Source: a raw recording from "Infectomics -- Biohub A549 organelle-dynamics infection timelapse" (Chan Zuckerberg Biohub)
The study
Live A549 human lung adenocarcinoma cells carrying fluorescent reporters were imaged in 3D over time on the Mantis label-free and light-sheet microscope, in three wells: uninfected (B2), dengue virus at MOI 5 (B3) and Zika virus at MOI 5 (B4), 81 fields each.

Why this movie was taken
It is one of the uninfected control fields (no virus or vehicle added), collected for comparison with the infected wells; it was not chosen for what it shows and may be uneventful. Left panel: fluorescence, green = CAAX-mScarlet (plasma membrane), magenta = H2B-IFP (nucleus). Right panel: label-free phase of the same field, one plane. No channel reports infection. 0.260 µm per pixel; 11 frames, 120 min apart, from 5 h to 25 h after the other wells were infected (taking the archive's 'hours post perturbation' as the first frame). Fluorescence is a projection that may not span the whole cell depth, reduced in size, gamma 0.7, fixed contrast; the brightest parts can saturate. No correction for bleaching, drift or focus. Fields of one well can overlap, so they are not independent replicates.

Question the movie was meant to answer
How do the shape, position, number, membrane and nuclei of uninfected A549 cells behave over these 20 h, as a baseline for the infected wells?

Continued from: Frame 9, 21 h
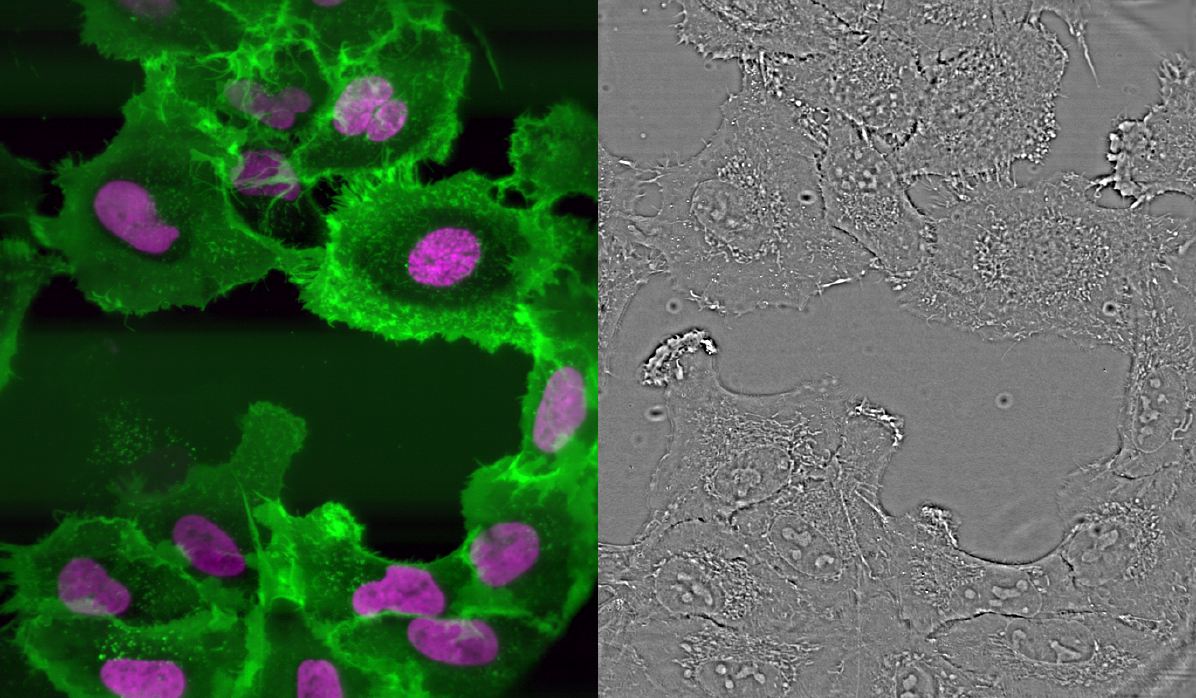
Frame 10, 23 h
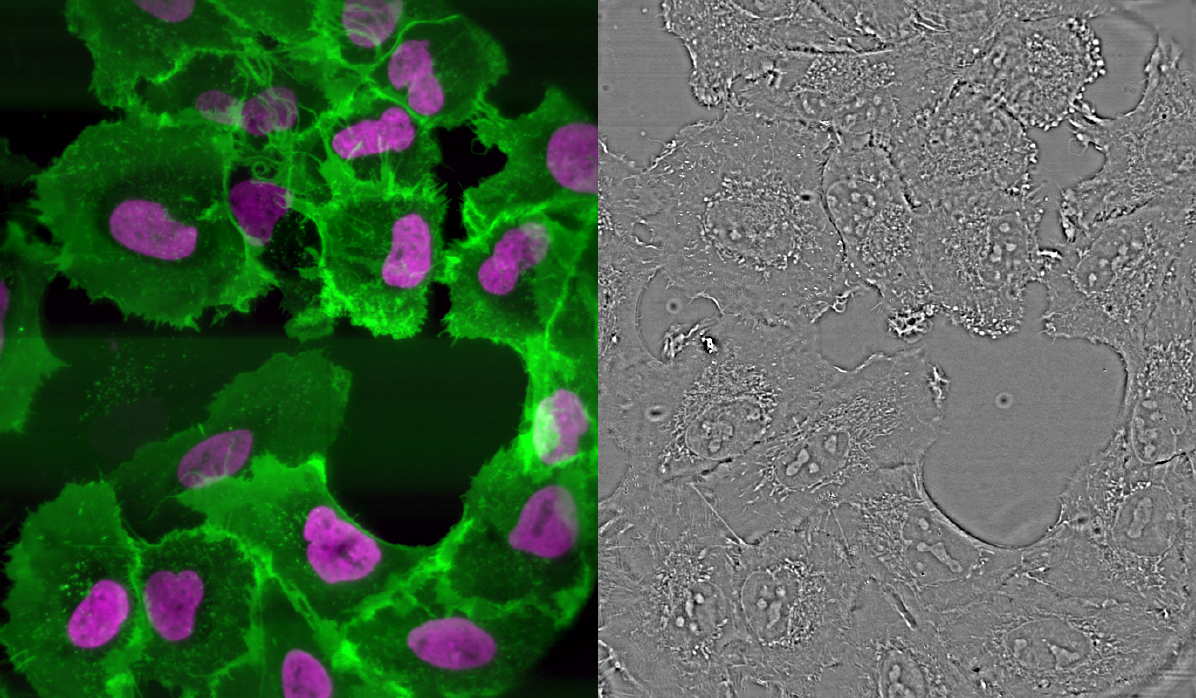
The central A549 cell has probably divided, which supports the prophase reading at 21 h. Its broad body and coarsely clumped chromatin are gone. A smaller cell sits in its place, its elongated H2B nucleus decondensed and its nucleoli distinct again in phase. The likeliest sister lies just above, its nucleus matching in area and within about 10% in H2B. The two-lobed nucleus to the right fits the mother's position better but carries about a quarter less H2B, and a cell could have crawled in from that side. Anaphase and cytokinesis fell between frames, so the pairing is inferred.

The upper cell's touching, unequal nuclei are no longer recognisable. A two-lobed nucleus now lies near their place, across a CAAX border from the likely sister, so whether that binucleate cell changed shape or divided is unresolved. The two dim nuclei persist in interphase, supporting their division before 21 h.

The lower cells keep narrowing the gap by crawling. The brighter cell has fanned its lamella into a broad sheet, its nucleus following by about one nuclear length, while the weakly expressing cell pushes on toward the upper left. The third front has lost its ruffle; its edge is now smooth and concave, probably tension rather than active protrusion.

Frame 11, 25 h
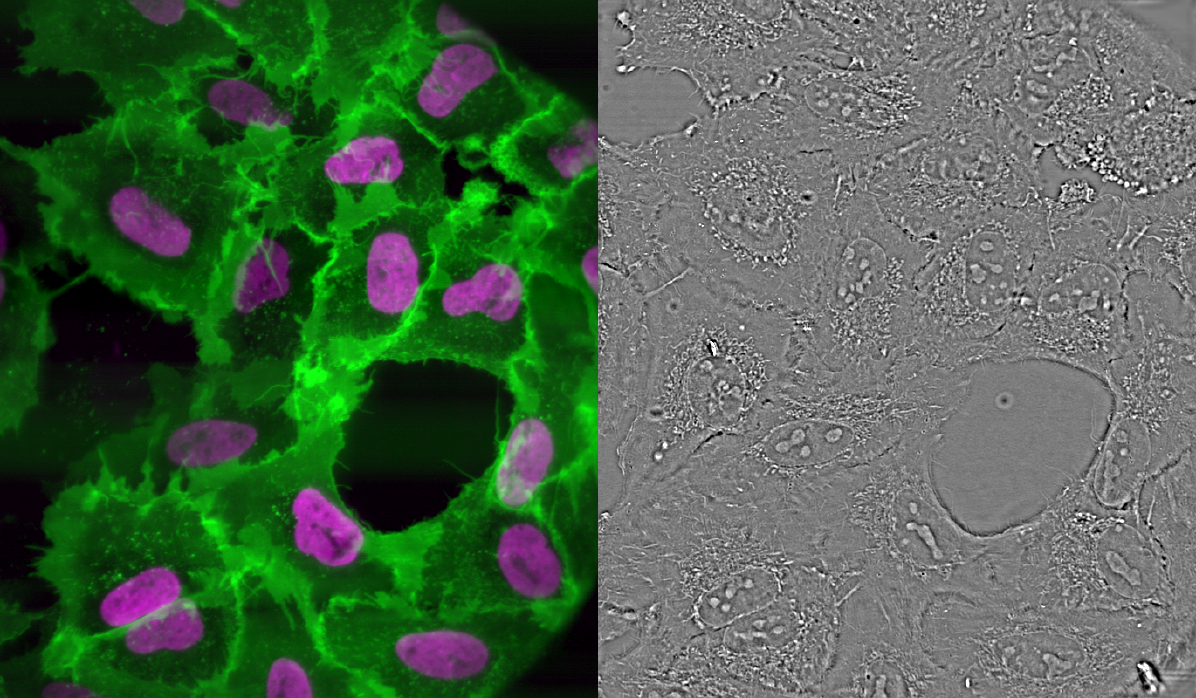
The A549 cells have closed most of the open substrate, leaving one rounded hole that shrank from about 1,850 to 1,200 µm², mainly by crawling into contact on its left side while its other margins moved only a few micrometres. The cell with the smooth concave edge has pushed a CAAX-rich arm up this side to meet the central cell, so the tension I inferred at 23 h did not exclude protrusion elsewhere along its edge. The two-lobed cell has spread against the central cell, closing their cleft and taking over the upper margin. The central cell has lost its spiky free front, which fits protrusion quieting on contact. Thin fibres over the bare ground suggest some edges also withdrew; without an actin marker, a contractile cable cannot be judged.

The weakly expressing cell's ruffle has gone and phase shows cells filling the ground ahead of it, although fluorescence still looks empty there.

Two lower-left cells whose nuclei stood about 20 µm apart at 23 h now press them against a shared CAAX line, so abutting nuclei can come from crowding as well as division. The central nucleus and its likely sister remain in interphase; no visible chromatin is mitotic.

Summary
These uninfected A549 cells behaved as a motile epithelial population, crawling by protrusion and retraction, making and breaking contacts, dividing and filling free substrate. At 5 h, parts of about six flattened cells were in view and about three-quarters of the ground was bare in phase. A broad contact formed at 7 h and had parted into retraction fibres by 9 h, and the cells overlapped in a cluster by 11 h, so early contacts were reversible. The lowest cell probably rounded at 7 h and divided by 9 h, partly out of view. The right-hand cell had probably divided by 15 h, the rounded lower-right cell with compact H2B by 17 h, the dim cell by 21 h, and the central cell, with coarsely clumped chromatin at 21 h, by 23 h. From 19 h, cells crawled into the open substrate from below, some led by ruffles. By 25 h, about 20 nuclei were visible, only about 6% of the ground was bare, and most of that was one rounded hole. Five divisions would not explain this increase, so many cells probably entered from outside the field.

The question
Partly answered. Shape was highly changeable: cells were fringed with spikes and ruffles when sparse (5–15 h) and had fewer free, ruffling fronts when crowded (25 h). Nuclei commonly moved a quarter to one and a half nuclear lengths per interval. CAAX marked edges, folds and overlaps, without sustained blebbing. Most nuclei stayed in interphase, with five probable divisions, none caught in anaphase, and no confirmed death; the compact cell with two small H2B bodies at 13 h was gone from its place by 15 h, fate unknown. Two-hour gaps, cells crossing the borders and weak expression prevent complete tracking or a division rate. One field cannot give the well's variation, and without infected fields it shows no infection effect.

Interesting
First, one cell is clear in phase but has only a few per cent of its neighbours' H2B and shows mainly CAAX puncta (17–25 h). It probably lost or silenced the reporters, and its puncta may be endosomes or autofluorescence. I am confident that fluorescence undercounts cells; the cause is open. Counting cells in phase, with DNA and endosome stains, would test this.

Second, lobed and paired nuclei occur without infection, including the upper cell with unequal nuclei at 17–21 h. This could reflect failed cytokinesis or mechanical deformation. Lobing is clear, binucleation moderately likely; whether that cell divided by 23 h is open. Imaging every 5–10 minutes in full depth, with a lamina marker, would separate these.

Third, the final hole has a smooth, rounded edge although earlier free edges were spiky. In other epithelia, cells protrude more at convex edges and form actin bundles with purse string-like movement at concave ones [PMC12527913], so tension along this concave edge may shape it. This is a guess, because closure was mainly by crawling. Actin and myosin imaging, laser cuts and separate Rac or myosin inhibition would test it.

